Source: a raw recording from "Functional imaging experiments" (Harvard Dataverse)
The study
Two-photon imaging of one mushroom body output neuron type (MBON03, MBON04 or MBON22) in 27 tethered Drosophila, each recorded in five 5-min trials: alone, before, during, and 1 h and 2 h after a second fly enters. The collection allows activity to be compared across social conditions and housing; the alone trial is each fly's control.

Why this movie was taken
It is trial 3 of 5 for one adult female, head-fixed on an air-supported ball and group-housed (inferred from the label "gro"); the second fly has just been let into the arena. Neurites of MBON03 (MBON-beta'2mp) express both reporters. Top, green: GCaMP6s (calcium). Middle: GCaMP6s dF/F, black (0 or less) to pale yellow (1.5 or more); F0 is each pixel's 20th percentile. Bottom, magenta: tdTomato, calcium-insensitive. Single plane, 0.311 µm/pixel, orientation unknown; 300 frames, 1.00 s apart, each the mean of 8 raw frames, aligned on tdTomato and smoothed. No timed stimulus; walking and encounters are not shown. Drift, deformation and bleaching are uncorrected, so changes shared with tdTomato may not be calcium. The authors excluded the first minute because scan onset may affect fluorescence.

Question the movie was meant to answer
Does calcium in MBON03 neurites change during the trial in which a second fly is let in, and if so, when, where and independently of tdTomato?

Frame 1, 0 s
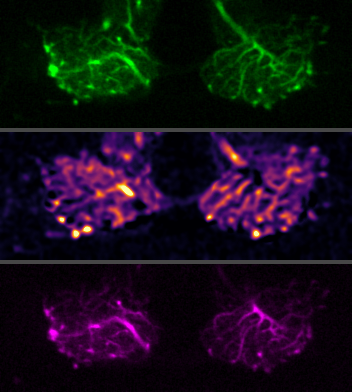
MBON03 is a mushroom body output neuron whose dendrites fill the β'2m and β'2p zones of the medial lobe. From other work, it is glutamatergic and collects cholinergic input from Kenyon cells at synapses that dopamine neurons can reweight. Activating the M4/6 group it belongs to drives avoidance (PMC4416108), but a driver line centred on MBON03 did not do so significantly (PMC4273436), so its own push may be weak or additive. Calcium in its neurites should therefore reflect Kenyon cell drive, plus inhibition and modulation. This trial asks whether that calcium shifts when another fly is present, through smell, sight, touch or the fly's own altered behaviour.

Two arbors, probably one from each hemisphere, flank the midline. On one side a thick neurite enters and divides into fine, radiating branches; the other side shows an oblique trunk, a fine mesh and swellings along its outer edge. A faint strand between them may be a midline-crossing process, as expected of a neuron whose dendrites lie in the lobe opposite its cell body and whose axon reaches both sides (PMC4273437).

Both arbors already sit above their F0, with GCaMP6s dF/F moderate across most branches and highest on a trunk segment and a few marginal swellings. That could be shared synaptic drive, but this is the excluded scan-onset period. Hot spots beside dark gaps suggest small displacements, and tdTomato's own baseline is unknown from one frame. The entering neurite is GCaMP6s-bright yet tdTomato-poor, so the reporters do not sample every branch equally. Activity is not yet established.

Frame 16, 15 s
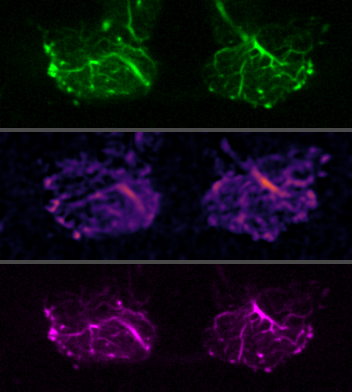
MBON03 calcium probably rises briefly and then falls in both arbors, on top of changes in which neurites are being imaged. GCaMP6s dF/F climbs across both meshes to a peak at 2 s while tdTomato changes little, which fits shared Kenyon cell or modulatory drive. The fall from that peak is mixed. The oblique-trunk mesh declines through 8 s, but its partner dips at 4 s together with tdTomato and both signals return by 7 s, so that dip is largely a displacement.

From about 8 to 10 s, different branches sharpen in both reporters and the entering neurite fades, so the brain has probably shifted in depth. The earlier suspicion of displacement is strengthened: the bright trunk near the branch point also gains tdTomato, so it is weak evidence of local calcium.

At 9 to 12 s the partner stays elevated while the oblique-trunk arbor declines, hinting at unequal drive between hemispheres. By 15 s the partner has dimmed too, though tdTomato still shows much the same branches; this is the cleaner sign of falling calcium. Scan onset remains a confound, and nothing links these changes to the other fly.

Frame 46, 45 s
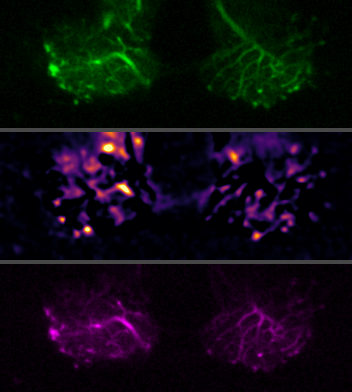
MBON03 calcium probably fluctuates over seconds and settles toward baseline after 40 s, but the brain then moves, so the bright patches at 45 s are not good evidence of activity. The oblique-trunk mesh is highest in GCaMP6s dF/F around 21 s and again at 30 to 32 s, with a trough at 28 s. Its partner mostly declines from 20 to 28 s and recovers only slightly around 34 s. Flares of the entering neurite and trunk beside dark gaps at 17, 26 and 29 s are mostly displacement. tdTomato itself fades slowly, so bleaching or early drift adds to the overall decline.

The fall after 35 s is cleaner in the arbor with the oblique trunk: its dF/F drops to about a quarter of its 32 s level by 43 s, while tdTomato shows similar branches and dims far less. That fits waning Kenyon cell drive or added inhibition.

At 45 s both reporters blur and dim. The other arbor loses its thick trunk segment and shows different fine branches, indicating a change of depth, possibly caused by the fly's own movement. The faint midline band probably comes into focus the same way. Because the two arbors shift unequally, the earlier hint of unequal hemispheric drive is weaker. Nothing here isolates a response to the other fly.

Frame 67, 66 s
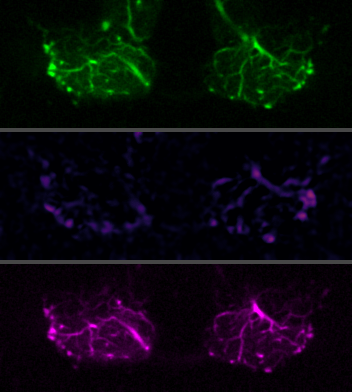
MBON03 calcium probably stays close to baseline apart from small changes, while the brain moves repeatedly between nearby depths. The cleanest change is from 48 to 52 s: GCaMP6s dF/F fades across both arbors while tdTomato shows nearly the same branches, consistent with slightly weaker Kenyon cell drive or added inhibition.

At 53 s both reporters dim and the branches change abruptly. The entering neurite then flares from 54 to 62 s, along with some of the same patches that lit up at 45 s. tdTomato gains in that neurite while the trunk beyond its branch point dims, so a lasting displacement, perhaps from the fly's own movement, is the likelier cause. Within it the oblique-trunk mesh rises modestly at 58 to 60 s and the partner mesh from 60 to 64 s with little tdTomato change, so some calcium may be mixed in.

By 66 s the entering neurite has faded and most dF/F is low. The remaining signal follows the trunk and marginal swellings that are also tdTomato-bright, so it does not show local excitation. This is just past the excluded minute, and nothing yet points to a social response.

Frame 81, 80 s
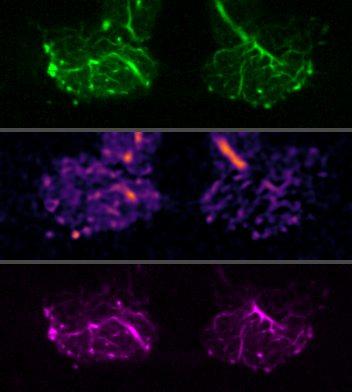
MBON03 calcium probably rises between 77 and 78 s, most convincingly in the arbor with the oblique trunk, and remains up at 80 s. There, GCaMP6s dF/F roughly doubles through the fine mesh as well as along the trunk, while tdTomato keeps nearly the same branches and does not brighten to match. That fits stronger Kenyon cell drive or relief from inhibition across many dendrites, though an undetected depth shift could still contribute.

Earlier steps are more ambiguous. Both meshes rise slightly at 69 to 70 s and sink again within about two seconds. The entering neurite jumps in dF/F by 71 s, dips at 73 to 75 s, then jumps again at 78 s. Because tdTomato thins at the trunk near its branch point and faintly gains in that neurite, displacement is likely mixed in. The partner mesh rises again at 74 s but gains nothing during the 78 s step, its patches still beside dark gaps, so unequal hemispheric drive remains only a possibility. With encounters unseen, the later rise cannot be tied to the other fly.

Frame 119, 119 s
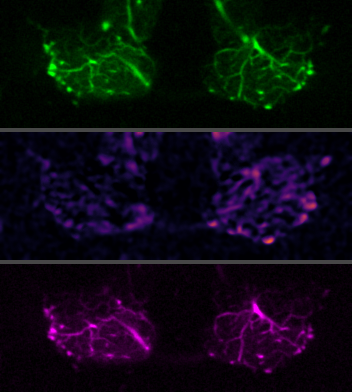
MBON03 calcium probably falls back from its 78 to 80 s rise first in the arbor with the oblique trunk, then rises weakly in both arbors before 119 s. GCaMP6s dF/F in the oblique-trunk mesh drops by about half by 83 s and is low by 93 s, while tdTomato keeps nearly the same branches. The partner mesh instead holds a slightly higher level from 85 to 91 s and dims by 95 s. This fits Kenyon cell drive or inhibition that differs in timing between hemispheres.

At 92 s and again at 97 to 100 s both reporters blur, most in the partner arbor, so the streaked dF/F there is likely motion. By 106 s tdTomato again resembles 80 s, yet the oblique-trunk mesh stays dark; this strengthens the case that its earlier rise was calcium. The entering neurite is bright again then without its mesh, so it does not report arbor-wide drive.

Both meshes brighten modestly at 108 to 113 s and are low at 116 to 117 s. At 118 s the partner mesh rises about fourfold within a second, and the oblique-trunk mesh about twofold, while tdTomato gains only a few percent. The partner's higher dF/F at 119 s is therefore probably mostly calcium, although its marginal swellings may also gain from depth. No social response is isolated.

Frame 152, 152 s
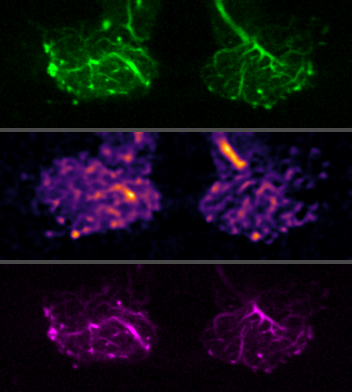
MBON03 calcium most likely rises for about ten seconds in one arbor and only briefly in the other, giving the trial's clearest hemispheric inequality so far. The partner mesh peaks briefly at 122 to 123 s, and both meshes are quiet from 125 to 129 s, although tdTomato still shows similar branches.

The partner arbor recovers by 130 s and is high by 132 s, with its entering neurite rising later, and stays high to 141 s. The oblique-trunk mesh stays low until it fills evenly at 141 s. Both collapse by 143 to 144 s. tdTomato in both meshes changes by only a few percent, supporting Kenyon cell or modulatory drive that is unequal in timing or strength between hemispheres, followed by its withdrawal or inhibition. From 144 to 147 s the branch point and a midline strand brighten in both reporters as the brain shifts depth, which adds nothing to the quiet meshes.

At 151 s both arbors jump and at 152 s the oblique-trunk mesh peaks. Its broad gain without matching tdTomato probably includes calcium, but the partner's branch point thins and branches change, so depth inflates the hot trunk and entering neurite. The trigger, social or otherwise, remains unknown.

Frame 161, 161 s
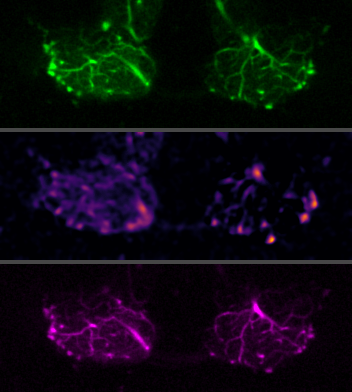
MBON03 calcium probably falls in both arbors from 152 to 155 s, then recovers mainly in the arbor with the oblique trunk. GCaMP6s dF/F drops across both meshes, almost to baseline in the partner, while tdTomato keeps nearly the same branches. The 152 s rise in the partner mesh therefore probably included calcium, as well as the depth change I noted.

By 157 s the oblique-trunk mesh fills again, fairly evenly and without a matching tdTomato gain, and it stays up through 159 s. The partner recovers only weakly as its tdTomato dims slightly. Unequal Kenyon cell drive or inhibition between hemispheres could explain this, but so could unequal tissue movement.

The entering neurite outlasts its mesh at 155 s, then fades by 159 s. At 161 s the branch point thickens in both reporters, and a faint midline strand appears in both. The partner's hot branch point and swellings, and probably the oblique trunk's hot end, thus mostly reflect a new depth. No social trigger is identifiable.

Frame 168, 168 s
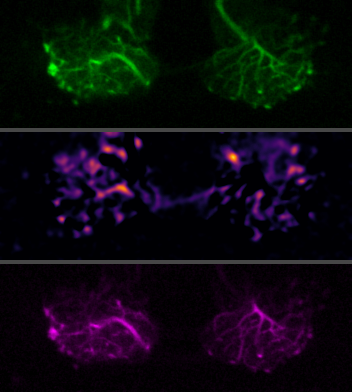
MBON03 calcium most likely falls to near baseline in both arbors, and then the brain moves to a new depth. The oblique-trunk mesh is already declining at 162 s, drops sharply by 163 s and is almost silent from 165 to 167 s, while tdTomato keeps the same branches at similar brightness. A decline over a few seconds suits GCaMP6s decay after Kenyon cell drive weakens or inhibition arrives.

The partner's branch point and swellings, and the oblique trunk's hot end, dim over the same seconds, but they lose tdTomato too. By 164 s their tdTomato is down by a fifth or more, and it partly recovers with their dF/F at 165 to 167 s. Their heat at 161 to 162 s was therefore mainly a change of plane, unlike the mesh signal.

At 168 s the patchy dF/F is mostly displacement. In both reporters the oblique trunk gains a curved segment, and the partner's thick branch point thins among different fine branches. The entering neurite now joins that branch point in GCaMP6s. A midline strand also appears, slanting along a different course from the earlier faint one, so it may be another crossing process. Neither change points to a social response.

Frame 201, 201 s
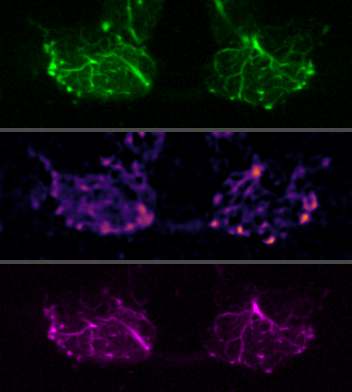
MBON03 calcium most likely rises three times, at 169 to 172 s, weakly at 187 s and again from 195 s, with near silence between. At 169 to 171 s GCaMP6s dF/F fills the oblique-trunk mesh evenly and the partner more weakly, just after the 168 s displacement, and tdTomato is then close to its usual pattern and does not brighten to match. Both meshes fade to almost nothing by 179 to 184 s. A smaller, fairly even rise at 187 s is gone by 191 s.

Both meshes fill again from 195 s. The oblique-trunk arbor leads by a second or two, but by 197 to 198 s the partner matches it, so this rise is largely shared. At 197 s tdTomato shows nearly the branches seen at 192 s, with a gain far smaller than that of GCaMP6s. This fits renewed Kenyon cell drive or relief from inhibition on both sides.

The entering neurite flares at 173, 185 and 195 s, even at 185 s when much of the mesh is dark, so it mostly tracks depth. At 201 s it fades as the partner's branch point thickens and a midline strand returns in both reporters, much as at 161 s. The partner's hot branch point and swellings therefore probably mix calcium with displacement. Nothing identifies the other fly as the trigger.

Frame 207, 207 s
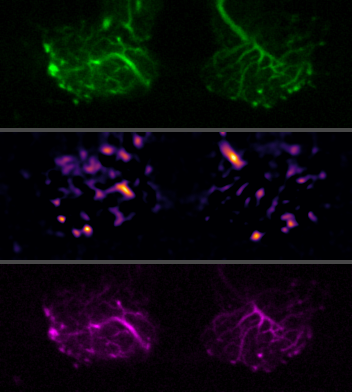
MBON03 calcium most likely falls toward baseline from 201 to 205 s, before the brain shifts depth. The oblique-trunk mesh loses most of its even GCaMP6s dF/F by 203 to 204 s, and the partner's branches fade more gradually, while tdTomato keeps the same branches at similar brightness. Loss over a few seconds fits GCaMP6s decay as Kenyon cell drive weakens or inhibition arrives, and supports calcium as the source of the earlier mesh rise.

The medial edge of that arbor, the midline strand and the partner's branch point outlast the mesh, then lose their signal abruptly at 206 s as the plane changes. Their excess at 201 s was therefore probably more displacement than calcium. Both meshes remain nearly dark at this new depth, consistent with low calcium.

By 207 s the trunk's curved segment strengthens in both reporters, the partner's branch point thins and the entering neurite flares, much as at 168 s. These patchy gains are mostly another depth change, not a demonstrable social response.

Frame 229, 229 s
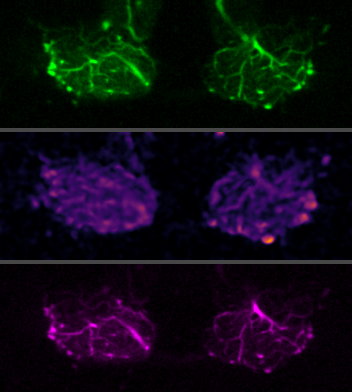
MBON03 calcium most likely rises in both arbors between 227 and 229 s, after two smaller rises. The brain returns by 211 s from the 207 s depth with both meshes quiet. At 212 s GCaMP6s dF/F fills the oblique-trunk mesh evenly within about a second, while tdTomato gains only a few percent on matching branches. The partner mesh follows at 214 to 216 s with its entering neurite as the first mesh fades, and the oblique-trunk mesh rises again at 216 to 218 s. This alternation suggests drive that differs in timing between hemispheres.

At 222 to 225 s the partner's branch point and swellings and a faint midline strand stay elevated, as at 161 and 201 s, so depth probably contributes there. Both meshes are nearly dark at 227 s.

At 228 s the brain jumps, with the curved trunk segment and a midline strand flaring. At 229 s it is back near its earlier plane and dF/F fills both meshes, most evenly in the oblique-trunk arbor. GCaMP6s there is about a third brighter than at 227 s, but tdTomato only about 6%, so shared Kenyon cell or modulatory drive, or release from inhibition, is a better explanation than displacement. The entering neurite is mostly dim at 229 s, again a poor guide to mesh calcium. No social trigger is identifiable.

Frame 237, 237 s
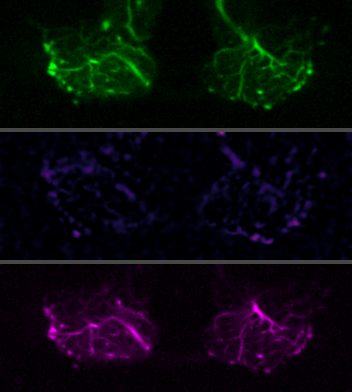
MBON03 calcium most likely stays high in both arbors until 232 s and is near baseline by 237 s. GCaMP6s dF/F still fills both meshes at 232 s but is almost gone at 237 s, when tdTomato again shows nearly the branches seen at 229 s at similar brightness. This return to a similar plane strengthens the case that the 229 s rise was calcium, now lost as Kenyon cell drive weakens or inhibition arrives.

The partner arbor's gain at 230 s includes its entering neurite, so some displacement may add to calcium there. Both meshes lose about two fifths of their dF/F between 232 and 233 s and keep falling to 235 s. GCaMP6s decay after a sudden loss of drive could probably account for that, though a slow depth drift begins at the branch point at the same time. By 236 s the medial edge, the midline strand and the partner's branch point brighten beside dark gaps, as at 201 s, then vanish within about a second, marking displacement more than local excitation. No social trigger is identifiable.

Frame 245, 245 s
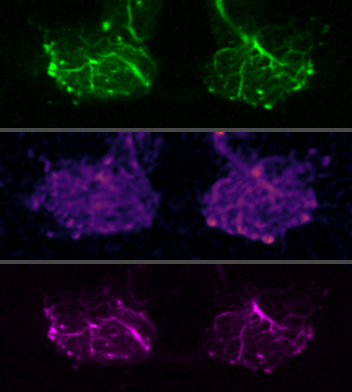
MBON03 calcium most likely rises in both arbors by 245 s, after a brief depth change. GCaMP6s dF/F then fills both meshes, slightly more strongly in the partner, while tdTomato shows nearly the 237 s branches and brightens only a few percent. This matched-plane comparison supports stronger Kenyon cell or modulatory drive, or release from inhibition.

From 238 to 241 s, the oblique trunk's curved segment and the entering neurite flare beside dark gaps as the partner's branch point thins, repeating the displacement at 168 and 207 s. Once the plane returns at 242 s, the oblique-trunk mesh is already elevated and the partner's less so. By 244 s the first dims while the second rises, then both climb. These opposite changes suggest partly independent hemispheric drive, although a slight tilt could contribute.

The entering neurite does not follow its mesh. It is brightest at 243 s, when its own tdTomato also peaks, and dims slightly by 245 s as the mesh nearly doubles, so it is still mainly a marker of plane. No social trigger is identifiable.

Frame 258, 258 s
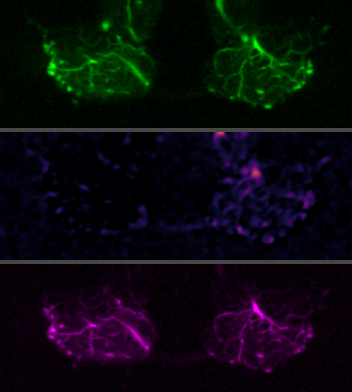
MBON03 calcium most likely becomes unequal between hemispheres, remaining high in the partner arbor from 251 to 256 s while the oblique-trunk arbor sinks to a third of that level or less. GCaMP6s dF/F fills both meshes at 251 s, the partner's more strongly. From 252 s the oblique-trunk signal survives mainly at the medial edge and as a faint mesh, and it is nearly silent at 253 and 257 s. tdTomato stays similar in both, so this is stronger support for partly independent Kenyon cell drive, modulation or inhibition than the opposite changes at 244 s, and the same arbor leads as at 132 to 140 s. A small tilt remains possible.

The preceding fall is less secure: at 246 to 250 s the partner's tdTomato dims and its dF/F is broken by dark gaps, so displacement lowers its signal while the oblique-trunk mesh fades more evenly. The partner's recovery by 251 s, with its entering neurite, may likewise mix calcium and depth.

By 258 s the partner mesh also drops to about a third of its peak without matching tdTomato loss, consistent with falling calcium. Its branch point and a faint midline strand outlast it, as at earlier depth shifts. No social trigger is identifiable.

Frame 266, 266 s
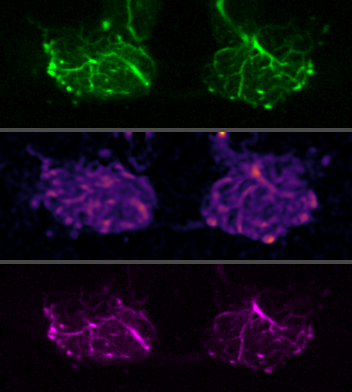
MBON03 calcium most likely rises in both arbors by 266 s, ending the hemispheric inequality seen at 252 to 257 s. GCaMP6s dF/F fills both meshes, including the oblique-trunk arbor that was nearly silent at 258 s, while tdTomato shows nearly the same branches and brightens far less. This comparison favours shared Kenyon cell or modulatory drive, or release from inhibition.

The rise has two steps. At 259 s, the entering neurite and curved trunk segment flare beside dark gaps, mostly from displacement. Both meshes fill by 260 to 261 s, then sag only slightly to 264 s as the partner's branch point and marginal swellings stand out in both reporters, so depth makes the signal look patchier than the calcium change warrants. Another shift at 265 s replaces the lower midline strand with a differently placed one, supporting two processes at different depths, and both meshes nearly double by 266 s.

Both mesh gains follow brain movement within a second or two, as at 228 to 229 s and 242 to 245 s. The fly's own movement may accompany the drive, but after the 206 to 209 s displacement the meshes stayed quiet until 212 s, so the link is loose. No social trigger is identifiable.

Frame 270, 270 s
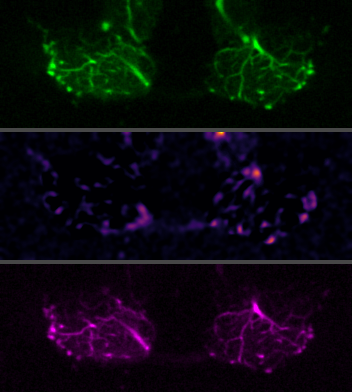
MBON03 calcium most likely falls from its 266 s high to near baseline in both meshes by 270 s, with the oblique-trunk arbor leading. That mesh weakens at 267 s and has lost about half its signal by 268 s, while the partner is still broadly filled at 267 s and breaks into patches over 268 to 270 s. tdTomato keeps nearly the same branches at similar brightness, so waning Kenyon cell drive or added inhibition fits better than displacement alone. The staggered loss again suggests unequal drive, but the brain also moves. At 267 s the entering neurite flares and the midline strand vanishes, then the strand returns at 268 s, so depth probably boosts the partner's signal briefly and sharpens the fall.

The partner's branch point and marginal swellings, the oblique arbor's medial edge and the midline strand outlast the meshes, beside dark gaps. tdTomato brightens at the branch point, medial edge and strand between 266 and 269 s while mesh calcium falls, so their persistence is mostly depth. At 266 s tdTomato there was close to average, so the heat of the branch point and medial edge then probably did include the shared calcium rise. No social trigger is identifiable.

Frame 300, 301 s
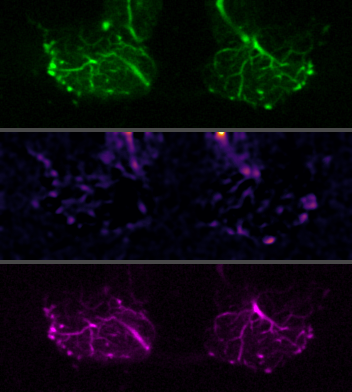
MBON03 calcium most likely rises once more in both arbors at 277 to 278 s and then stays low to modest through the end of the trial. At 276 s the entering neurite and curved trunk segment flare as the brain moves. By 277 s GCaMP6s dF/F fills the oblique-trunk mesh and, less strongly, the partner. At 278 s GCaMP6s in both meshes is about a fifth brighter than at 274 s on nearly the same tdTomato branches, which change by only a few percent, so Kenyon cell drive or modulation is the likelier cause. The oblique-trunk mesh is low again by 281 s, and the partner fades more slowly, by 284 s. Depth still shapes the pattern, because the medial edge, midline strand and branch point gain tdTomato at 278 s.

The partner mesh recovers modestly from 287 to 291 s, after another movement, with little in the oblique-trunk arbor. Both arbors are nearly silent at 286 and 295 s. By 301 s the entering neurites on both sides flare while the meshes recover only patchily and the midline strand stays faint, so displacement probably dominates.

Across the trial, MBON03 calcium probably fluctuates over seconds, sometimes unequally between hemispheres and independently of tdTomato, with no evident sustained shift. Linking this to the other fly requires encounter timing.

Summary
MBON03 probably fluctuated between low and moderate calcium over seconds, without a lasting change of state. From other work, its dendrites in the β'2 zones pool cholinergic Kenyon cell input, which dopamine can reweight, and the glutamatergic M4/6 group it belongs to drives avoidance when activated together (PMC4416108). GCaMP6s here therefore reports mainly dendritic drive, not spikes directly.

Both arbors began elevated at 0 to 2 s, during the excluded scan-onset period, and mostly settled near baseline by 40 to 66 s. Calcium then probably rose in the oblique-trunk arbor at 78 to 80 s, in the partner at 132 to 141 s with the oblique-trunk arbor joining only at 141 s, and in both at 151 to 152 s. It stayed higher in the oblique-trunk arbor at 156 to 162 s and rose mainly there at 169 to 172 s. Both arbors rose around 195 to 201, 229 to 232, 245, 260 to 267 and 277 to 278 s, with smaller alternating rises at 212 to 218 s. From 251 to 256 s mainly the partner stayed high. The excursions were larger after about 150 s. Repeated brain movement produced many of the hot branches.

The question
The movie answers this partly. MBON03 calcium probably changes within the trial, largely independently of tdTomato. The best evidence is broad filling of the meshes at 141, 197, 229, 245, 266 and 278 s: in similar planes GCaMP6s gains roughly 20 to 35% while tdTomato gains 0 to 8%, and the brightness of the main tdTomato branches does not predict mesh GCaMP6s. The entering neurites, midline strands, medial edge and branch point follow their own tdTomato closely, so they mostly mark depth. The first minute is unsafe.

Whether the other fly causes any rise is not answered. The same fly's alone and before trials also show fluctuations over seconds, correlated between arbors to a similar degree. Relative to slow drift, they are about 1.2 to 1.3 times larger in this trial than before, and about 1.5 to 1.6 times larger than alone. They are as large or larger 1 h and 2 h later. That could reflect company, time under the laser or time on the ball, and this is one fly with encounters unseen.

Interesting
The two hemispheres may receive partly independent drive. At 132 to 140 s and 252 to 257 s the partner arbor stays high while the other is low, and at 156 to 162 s the order reverses. Lateralised odour, touch or dopamine could do this. Confidence is moderate to low, because tilt could contribute and most rises are shared. Volumetric imaging with tracked encounters, or one-sided antennal stimulation, would test it.

Calcium rises can fill whole meshes evenly, as at 245 s, suggesting distributed Kenyon cell input or release from inhibition. One candidate is the GABAergic MBON-γ1pedc>α/β, which synapses onto the outer dendrites of MBON03 (PMC7909955, PMC6198041). Confidence is moderate for the rise and low for its cause. Imaging Kenyon cell axons alongside MBON03, then silencing MBON-γ1pedc>α/β, could separate these.

Several rises follow abrupt brain displacements within a second or two, as at 169, 229, 245, 266 and 277 s, and the meshes are on average low just before them. The alone and before trials show no such pattern, while the later trials show a weaker one. The fly's own movement may accompany the drive, since walking recruits much of the fly brain in other work (PMC10168698). Confidence is low; ball tracking would test it.

The entering neurites are GCaMP6s-bright but tdTomato-poor, and often flare without their meshes. Reporter targeting or another labelled cell could explain the mismatch, and depth explains most flares. Confidence is high for the mismatch and low for its cause. Single-cell labelling and a high-resolution depth stack would resolve it.

